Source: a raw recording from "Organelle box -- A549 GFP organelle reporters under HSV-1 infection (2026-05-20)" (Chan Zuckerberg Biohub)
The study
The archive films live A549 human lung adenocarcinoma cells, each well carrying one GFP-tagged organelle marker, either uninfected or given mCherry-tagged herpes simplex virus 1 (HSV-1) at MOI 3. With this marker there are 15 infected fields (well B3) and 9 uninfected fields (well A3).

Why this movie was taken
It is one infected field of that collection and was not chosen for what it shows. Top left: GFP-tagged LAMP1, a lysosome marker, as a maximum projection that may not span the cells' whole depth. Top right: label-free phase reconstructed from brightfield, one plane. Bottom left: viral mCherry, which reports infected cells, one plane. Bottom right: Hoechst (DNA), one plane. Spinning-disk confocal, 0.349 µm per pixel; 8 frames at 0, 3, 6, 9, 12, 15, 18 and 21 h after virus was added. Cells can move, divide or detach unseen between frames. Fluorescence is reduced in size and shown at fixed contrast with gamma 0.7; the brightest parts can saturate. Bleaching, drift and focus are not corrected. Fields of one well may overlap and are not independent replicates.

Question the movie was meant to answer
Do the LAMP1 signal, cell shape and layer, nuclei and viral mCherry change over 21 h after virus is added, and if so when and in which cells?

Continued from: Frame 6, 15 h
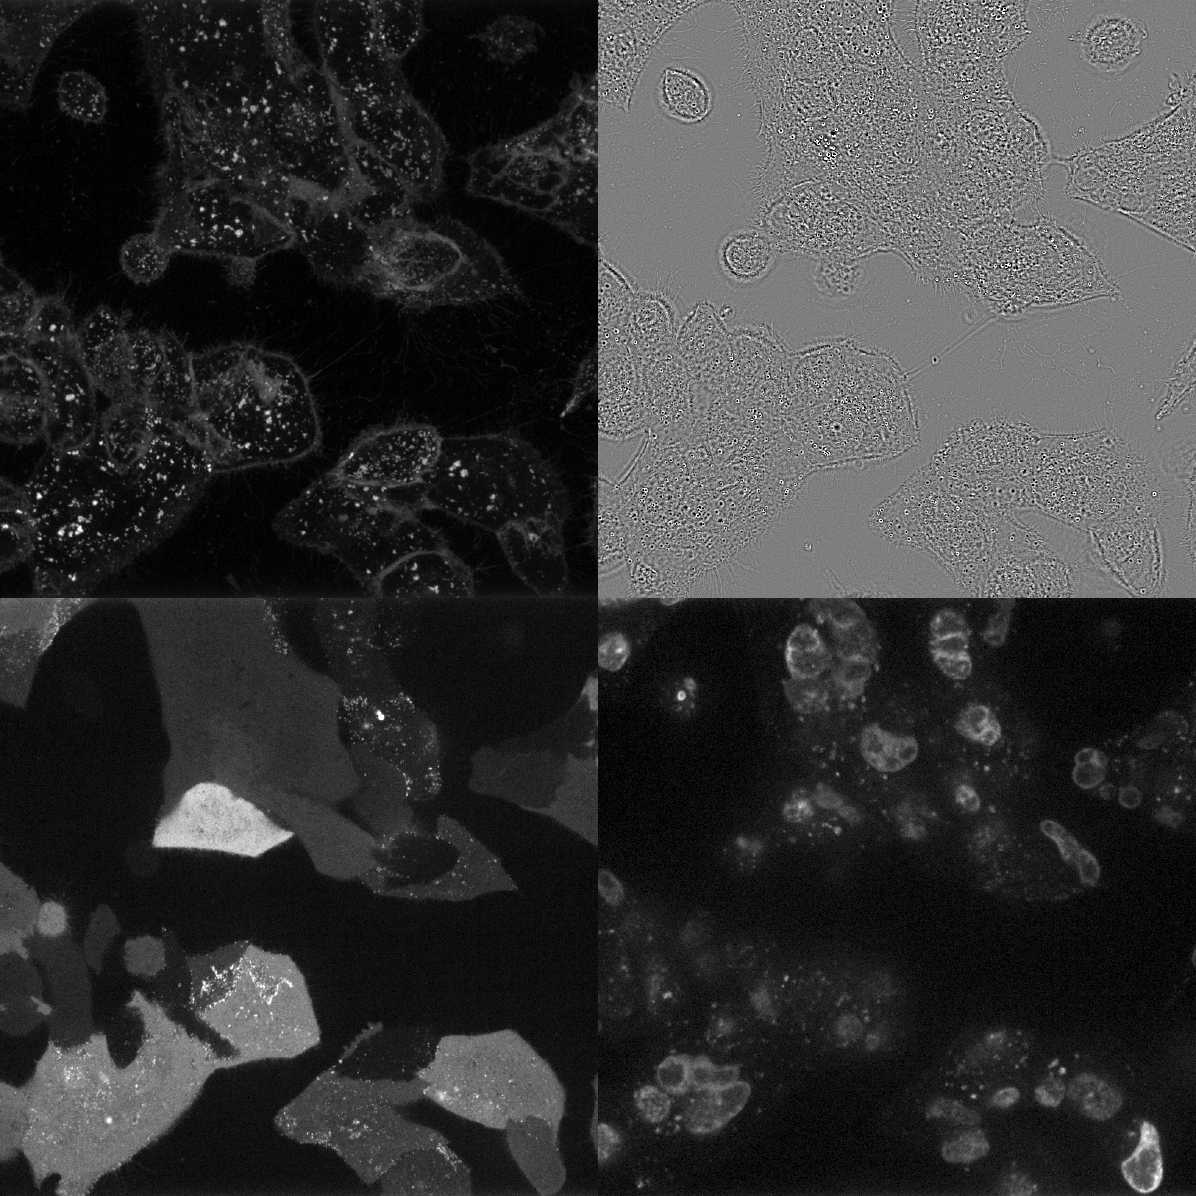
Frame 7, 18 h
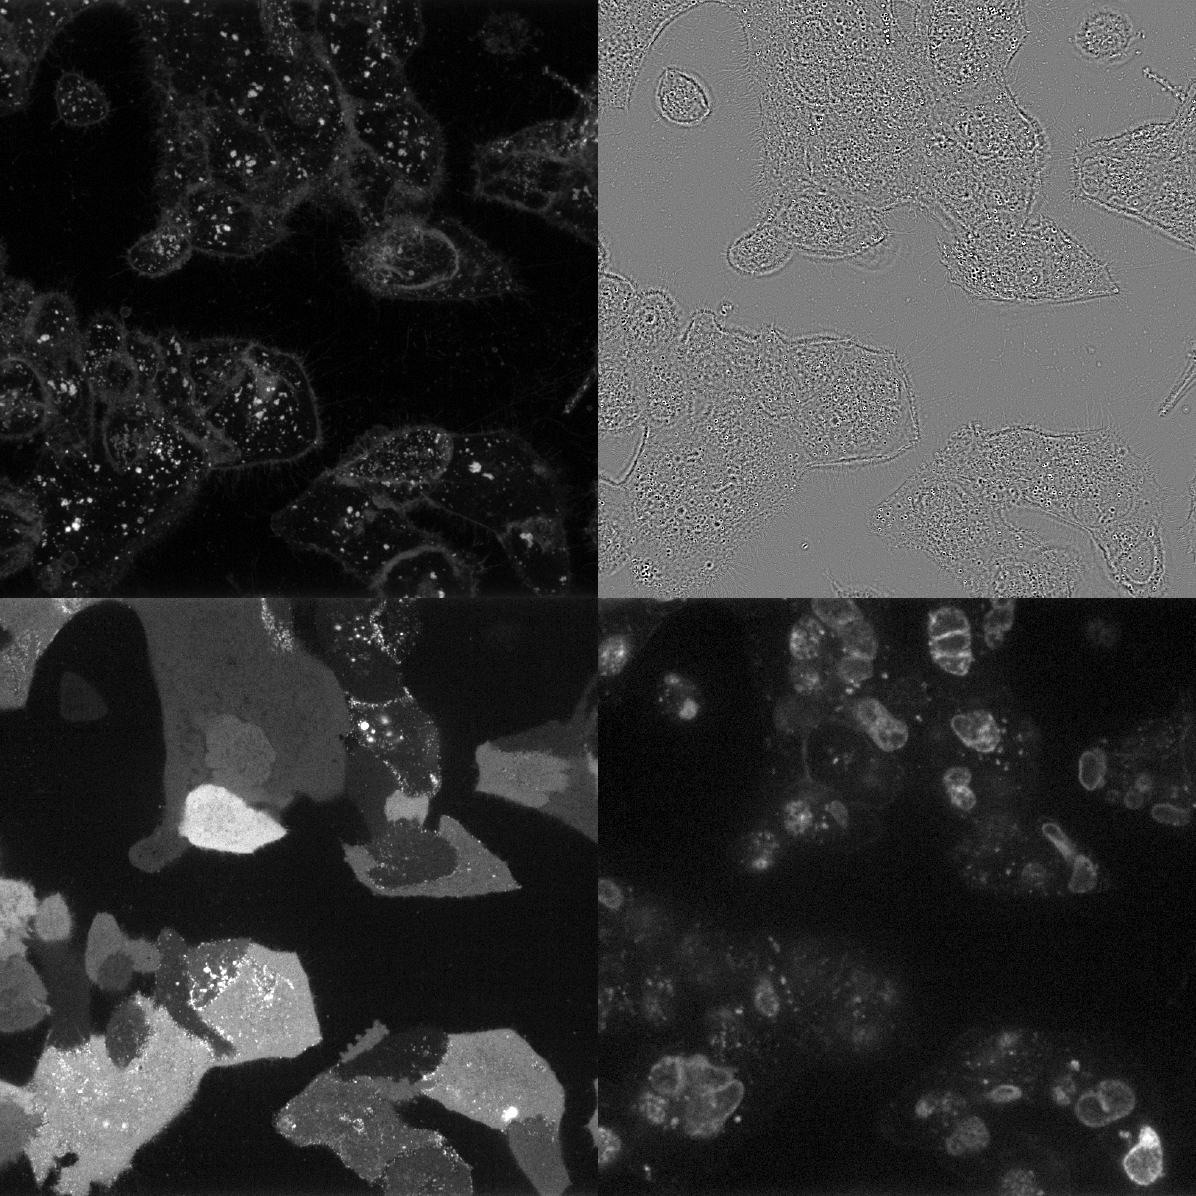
The upper probable syncytium gains no clear new cell. The nearly mCherry-dark rounded cell below it now presses against it through a bulb-like extension, and its mCherry has risen almost to the syncytium's level. Mixing cytoplasm could do that, but LAMP1 still outlines nearly all of this cell around its own cluster of lysosomes, and faint mCherry was already present at 15 h, so renewed contact plus its own expression fits better than fusion. Inside the syncytium's outline a brighter mCherry patch has become sharply bounded, and a LAMP1 ring partly encloses it, so one cell there is probably unfused or overlapping. The brightest cell has contracted by about a fifth and keeps its sharp border. The syncytium has also withdrawn its lower arm, and the gap in the lower-right group has widened, so contraction continues.

Two neighbouring cells with little diffuse mCherry carry foci over their nuclei, largest in the lower cell, and a dense row of puncta along their shared border. This fits nuclear viral assembly alongside export to contacts, if the tag is on a virion component. In the lower-central pair, the jagged rows have become coarser clusters, perhaps aggregates or endocytosed particles.

Chromatin forms rims and bands around dark nuclear compartments, and nuclei in the lower syncytium are tightly packed. LAMP1 puncta stay coarse but separate, without lysosomal collapse.

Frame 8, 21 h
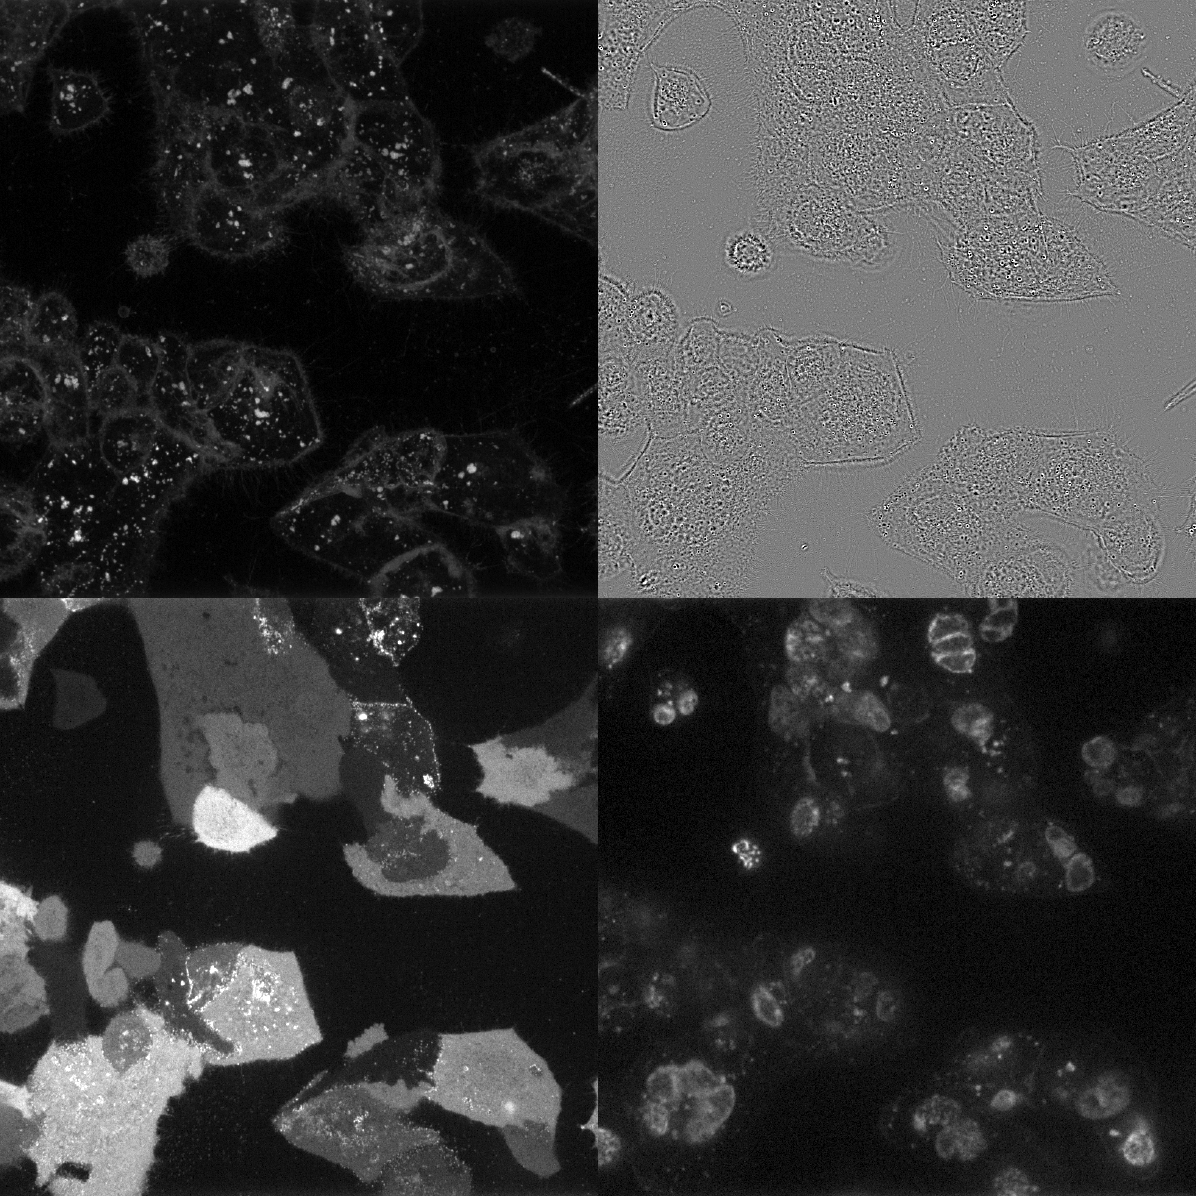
The small rounded cell beside the upper syncytium has probably died by apoptosis. It has separated as a shrunken, mCherry-positive sphere with its DNA condensed into several bright balls, and its coarse lysosomes are no longer distinct. Its mCherry is now brighter than the syncytium's, through its own expression or concentration as it shrank. That fits a cell that kept its own contents and was only pressed against the syncytium, though pinching off is possible.

Elsewhere infected cells mostly stay attached, and bare area holds near half the field, so cell death remains piecemeal. The brightest cell keeps contracting. The oval cell embedded in the lower syncytium has gained mCherry and large foci, through its own late viral expression or seepage from its neighbour. Larger mCherry puncta now spread through the lower-central cell, while a dense row persists at its contact, suggesting continued assembly or uptake alongside export. In the right group, a once-separate patch now joins the pointed cell at a matching level, by fusion or shape change.

Rimmed nuclei and coarse, separate LAMP1 puncta persist, so even this late the lysosomes have not visibly collapsed.

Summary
HSV-1 converts cells into virus factories: viral proteins accumulate, the nucleus becomes a replication compartment, and new particles and surface glycoproteins reach neighbours. At 0–3 h this sheet of A549 cells was nearly closed, with many small LAMP1 puncta and no visible mCherry. By 6 h, neighbours were pulling apart on retraction fibres while only two cells were mCherry-positive, one of them barely. From 9 h, mCherry rose unevenly and some chromatin formed rims around dark interiors, consistent with replication compartments. By 12 h large bare areas separated islands, two probable syncytia enclosed clustered nuclei, and sparse mCherry puncta edged a few cells. By 15 h puncta formed dense rows at some contacts, and lysosomes were coarser. At 18 h a rounded cell pressed against the upper syncytium while keeping its LAMP1 outline; at 21 h it had separated with DNA condensed into bright balls, probably apoptosis. Most island cells remained attached. Shared cytoplasm was never tested directly, so all fusion here remains probable.

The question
The movie answers most of it. All four features change. Bare area grows from about 1% of the field at 0 h to 10% at 6 h, 39% at 12 h and 49% at 21 h, and retraction includes mCherry-dark cells. Two uninfected fields did the opposite, closing their gaps from 20–30% bare to 1–3%, while two other infected fields opened like this one. Retraction therefore goes with infection rather than imaging alone, although it precedes visible mCherry in most cells. mCherry appears in two cells at 6 h, in more than ten at 9 h and in much of the remaining layer by 12–21 h, always unevenly. Rimmed nuclei appear at 9 h in an advanced cell and are common by 15–21 h; the uninfected fields show dividing cells and no comparable rims. LAMP1 puncta coarsen from 12 h, from a mean apparent area near 1.3 µm² at 0 h to about 2.2 µm² at 21 h, while those in the uninfected fields shrink slightly. This is clearest in the upper probable syncytium, because the lower one contains a cell with coarse puncta from the start. Hoechst also dims in uninfected cells, so dimming is not a viral effect. These fields come from one well per condition, focus limits claims about nuclei, and three-hour gaps blur cell histories.

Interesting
1. Diffuse mCherry and puncta separate. The brightest cell beside the upper syncytium stays smooth, while a dimmer neighbour has puncta along its margin from 15 to 21 h. Puncta may mark assembly, export or uptake rather than reporter amount. The difference is clear, its cause unknown. Identifying the tagged protein, then staining capsid and gE with electron microscopy, would test this.

2. Probable fusion is selective. Sharp mCherry borders persist beside the upper syncytium, and from 18 h a brighter, sharply bounded patch lies within its outline, partly ringed by LAMP1, probably an unfused or overlapping cell. Confidence is moderate. Mixing differently labelled cells, z-stacks and gB-null virus would test it.

3. Rounding may be reversible. The isolated upper-left cell, rounded around compact DNA at 12 h, gains faint but rising mCherry from 15 h and is angular at 21 h, with DNA in separate round bodies. Its neighbour rounded in the same interval but was probably apoptotic by 21 h. The survivor may have respread after abnormal division, or could be late in dying. Confidence is low to moderate. Faster imaging with caspase and mitotic reporters would decide.

